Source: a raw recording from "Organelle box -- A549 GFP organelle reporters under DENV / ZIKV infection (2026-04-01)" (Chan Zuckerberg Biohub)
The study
Live human lung adenocarcinoma A549 cells, each well carrying one GFP-tagged organelle marker, were imaged in 3D every 6 h on a spinning-disk confocal, in wells left uninfected or given Dengue or Zika virus. The collection allows organelles and cells to be compared across these conditions.

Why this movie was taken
It is one uninfected control field, from well A2, one of two control wells (18 fields) with this marker; it was not chosen for what it shows. Left: GFP-tagged SEC61B, marking the endoplasmic reticulum, as a maximum projection that may not span the whole cell depth. Right: label-free phase of the same field, one plane, reconstructed from brightfield. Both panels are grey; no channel reports infection, and the predicted nucleus and membrane channels are not shown. 0.352 µm per pixel. Only 4 frames, at 0, 6, 12 and 18 h after the first; filming began a few hours after virus was added to the infected wells. Cells can move, divide or detach unseen between frames. Fluorescence is shown at reduced size, fixed contrast and gamma 0.7; the brightest parts can saturate. Bleaching, drift and focus are uncorrected. Fields of one well may overlap.

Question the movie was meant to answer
Without virus, what do the cells and their SEC61B signal look like over 18 h, and what, if anything, changes?

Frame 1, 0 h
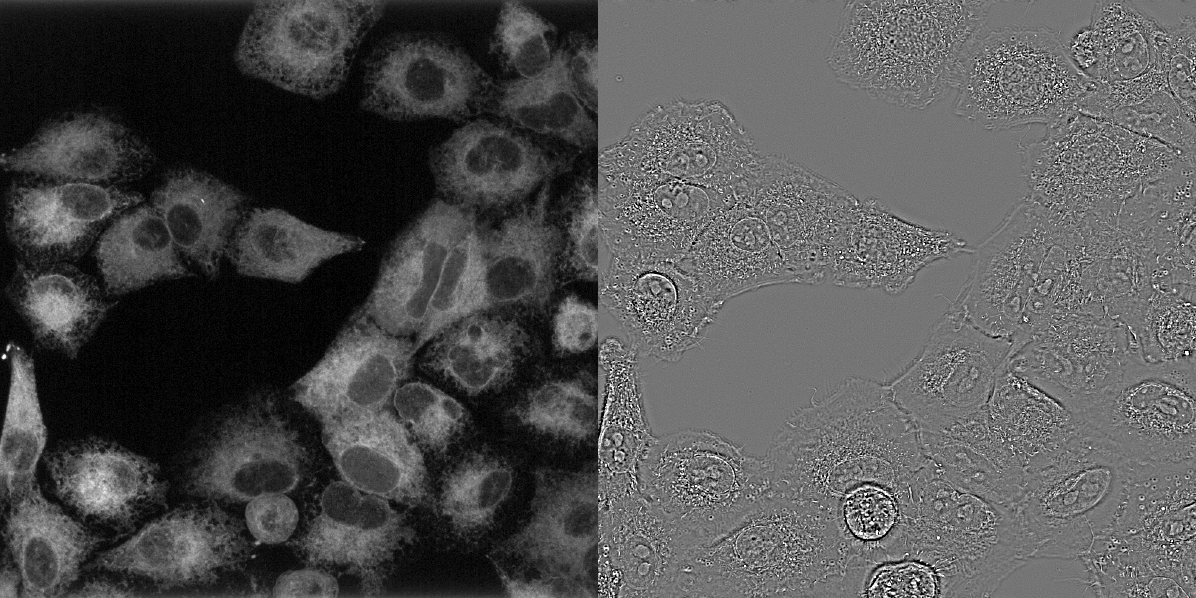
These A549 cells, an epithelial line from human lung adenocarcinoma, carry GFP on SEC61B, a small tail-anchored subunit of the SEC61 translocon, the channel through which ribosomes feed new secretory and membrane proteins into the endoplasmic reticulum. The ER is one continuous membrane: the nuclear envelope, dense perinuclear sheets, and tubules that motors and microtubules draw outward. In other work, Dengue and Zika viruses translate their polyprotein at this membrane and fold it into replication compartments (PMC8041242), so this uninfected field shows what the ER does from growth, division and migration alone.

At the start the ER looks interphase-like in most cells. SEC61B is densest beside the nucleus, outlines many nuclei as a thin rim, and loosens into a lacy network toward the margins; nuclear interiors are dark because they lack ER. Signal differs between neighbours, probably through both expression and cell thickness. The cells form patches around open substrate, about a fifth of the field. One cell tapers into the gap, suggesting migration, and phase shows a thin thread from its tip already touching the opposite patch. Two rounded cells near the lower edge show no clear nuclear rim and keep fine fibres to the substrate, so they are probably in mitosis, when the envelope merges into the ER (PMC11239909), although cells losing adhesion also round. In the upper patch, three broad cells show no clear nucleoli in phase. Two elongated nuclei lie side by side, perhaps recent sisters or a binucleate cell.

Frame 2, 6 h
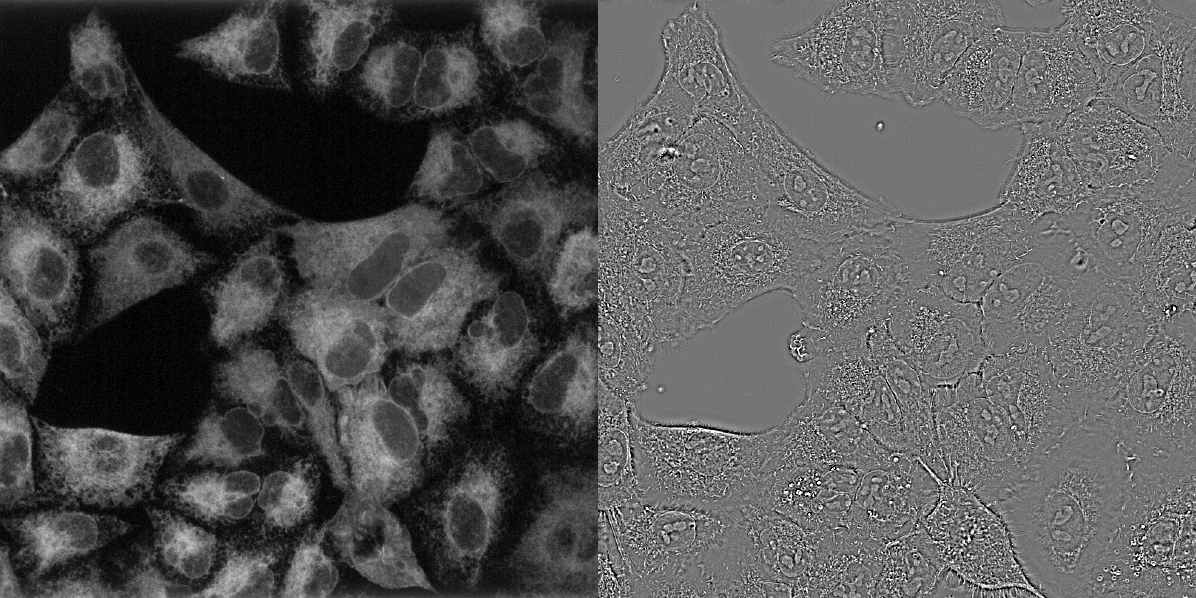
The A549 cells have migrated, spread and probably divided, roughly halving the open substrate. Where only a thin thread joined the left and right patches, cells now meet broadly, separating an upper from a lower gap; a third opening remains at the upper left corner. Some borders curve smoothly inward, notably along the underside of the upper gap, suggesting tension between adhesion sites, perhaps carried by actin cables that are not labelled here.

Neither rounded cell near the lower edge remains in view as such. Near the site of one, two neighbouring cells have closely apposed nuclei, with SEC61B heaped on the sides facing away from each other, which fits recent daughters. In the upper patch, the three broad cells seen before have given way to three pairs of smaller cells, probably three divisions in 6 h. Another cell near the lower edge has a dark, irregular centre without an SEC61B rim, and its margin has withdrawn, leaving fine retraction fibres in phase: probably entering mitosis, when adhesions are dismantled (PMC9106588), though detachment can look similar. The two elongated nuclei are still together, but phase shows a seam running between them to a three-cell junction, so they probably belong to two neighbours whose ER signals merely abut.

In most cells nuclear rims, dense perinuclear membrane and peripheral network persist, so the ER is being reshaped along with moving cells without obvious collapse or fragmentation. One nucleus beside the lower gap has small ER-rimmed lobes, possibly micronuclei.

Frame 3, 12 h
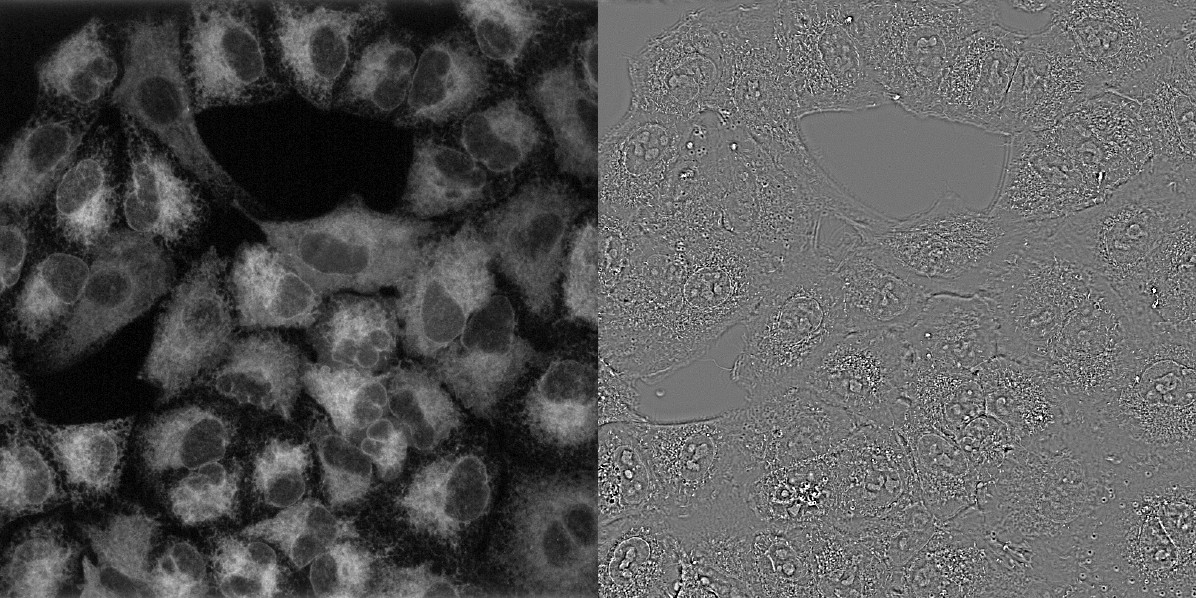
The A549 cells are closing the sheet: open substrate has halved again, to about 6% of the field, as bordering cells moved and spread, and nuclei are more closely packed. A dim cell on the left of the upper gap, recognisable by a bright SEC61B spot beside its nucleus, has carried that nucleus about 36 µm, compared with about 15 µm in the previous interval; it now touches the upper patch, so this gap is enclosed by cells. At the lower gap, the dim cell on the upper margin has elongated along the edge and cells from the right have advanced. Proliferation probably contributes. Where one large cell lay at upper left, two smaller cells now sit side by side, plausibly its daughters, although the division was not captured. Near the lower edge, the cell with retraction fibres is gone and smaller cells with rimmed nuclei occupy its place, which would fit a completed division.

Several central cells have clustered, multilobed nuclei, each lobe outlined by SEC61B. These could be irregular nuclear re-formation after faulty mitosis, micronuclei or deep envelope folds; a projection cannot separate them. Seen here without virus, such lobing cannot by itself be read as infection.

Perinuclear ER and peripheral network persist, with no obvious collapse or new bright aggregates. The cell now forming the underside of the upper gap has a single nucleus and is probably one of the two with elongated nuclei, again favouring separate neighbours over a binucleate cell, although 6 h gaps leave the match uncertain.

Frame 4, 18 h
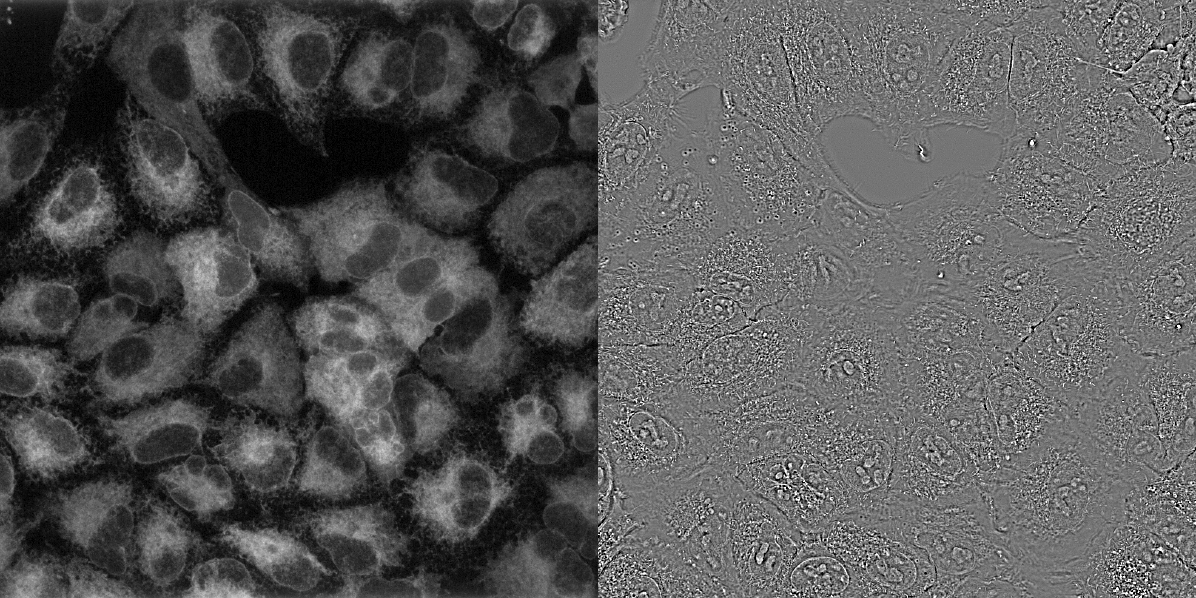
The A549 cells have nearly completed the sheet, with open substrate down to about 3% of the field. Cells now cover the lower gap, and the upper one has halved as a cell on its upper border pushes a pointed, ER-containing extension into it; the upper left corner is still partly bare. Phase shows cell material across most dark seams between SEC61B signals, so these are probably thin, ER-poor margins rather than open substrate. At the upper right edge a few cells look contracted, with small sharp openings between them, so the sheet is not uniformly settled.

Near the closed gap, two small, dim cells with abutting nuclei look like sisters. They could be daughters of the dim cell that bordered it, but a larger dim cell lying over the former gap could be that same cell moved forward, and the 6 h interval hides which. The central cluster still has lobed, ER-rimmed nuclei, as does a cell below the former gap, so these shapes are not just a brief stage of mitotic exit. Above the cluster, three nuclei lie in ER that looks continuous, but in phase the upper one sits in its own granular cytoplasm, separated by a smoother band. That favours at least two cells, the lower one perhaps binucleate or a pair of recent sisters.

Over 18 h without virus, the nuclei counted in the field rose from about 36 to about 54, while perinuclear ER, nuclear rims and peripheral network persisted.

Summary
SEC61B reports the ER, a single membrane system that forms the nuclear envelope, packs densely around the nucleus and spreads into a peripheral network that must be remodelled as a cell moves or divides. At 0 h the A549 cells stood in patches around broad open substrate, joined across it by only a thin thread. Most had spread, interphase-like ER, and two near the lower edge were rounded, probably in mitosis. By 6 h the patches had met broadly and left separate gaps, some with smooth, inward-curving borders. In the upper patch three broad cells had been replaced by three pairs, probably by division, and a cell with retraction fibres and no nuclear rim was probably entering mitosis. By 12 h the gaps had shrunk and nuclei were more crowded. By 18 h the lower gap was covered, while a pointed, ER-containing extension reached into the remaining upper one. Open substrate fell from about 22% of the field to 12, 6 and 3%, and nuclei counted by eye rose from about 36 to about 54. Migration and spreading clearly contributed to closure. Proliferation very probably did too, although no division was followed through and cells may have entered from outside the field. Through all of this, perinuclear ER, nuclear rims and peripheral network persisted in most cells.

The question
The movie answers the question partly. All four frames show that uninfected cells keep a recognisable ER, without widespread collapse, fragmentation or new large bright aggregates. By contrast, in one Dengue field of the same dataset many cells have compact, bright SEC61B masses beside the nucleus at 12 and 18 h, in line with the perinuclear ER clusters described for Zika virus (PMC10754076). What changes here is mainly cell density, shape and position, in every interval. SEC61B brightness averaged over cell-covered area stays nearly level (within about 6%). It varies strongly between neighbours, and lobed or multiple nuclei occur in other uninfected fields too, so neither feature alone would indicate infection. One field at 6 h intervals cannot give division rates, reliable lineages or fine ER dynamics. Uncorrected bleaching and focus prevent firm conclusions about SEC61B abundance. One Dengue field cannot establish a virus effect; that needs the full infected set.

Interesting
1. Some cells have lobed or clustered, ER-rimmed nuclei, including one right of centre at 0 h and the central cluster at 12 and 18 h. This could reflect chromosome mis-segregation, micronuclei or folded envelopes. I am confident of the lobing but not its cause. Histone and lamin labels, imaged every few minutes in 3D, would separate these.

2. Along the upper gap at 6 h, dense ER comes close to the inward-curving lower border, whereas the cells on the opposite border have broad, ER-poor margins. In other epithelia, ER forms sheets at concave edges and tubules at convex ones, driven by cytoskeletal forces (PMC12527913). I am moderately sure of the pattern, which is weak when all edges are pooled; cell thickness could contribute. Actin and microtubule labels, with local myosin inhibition, could test it.

3. Apparently continuous ER does not prove one cell. Two elongated nuclei looked as if they shared ER at 0 and 6 h, yet phase at 6 h shows a seam between them, so they are probably neighbours. Three nuclei in a similar arrangement at 18 h probably span at least two cells. A membrane marker and frequent imaging would decide.

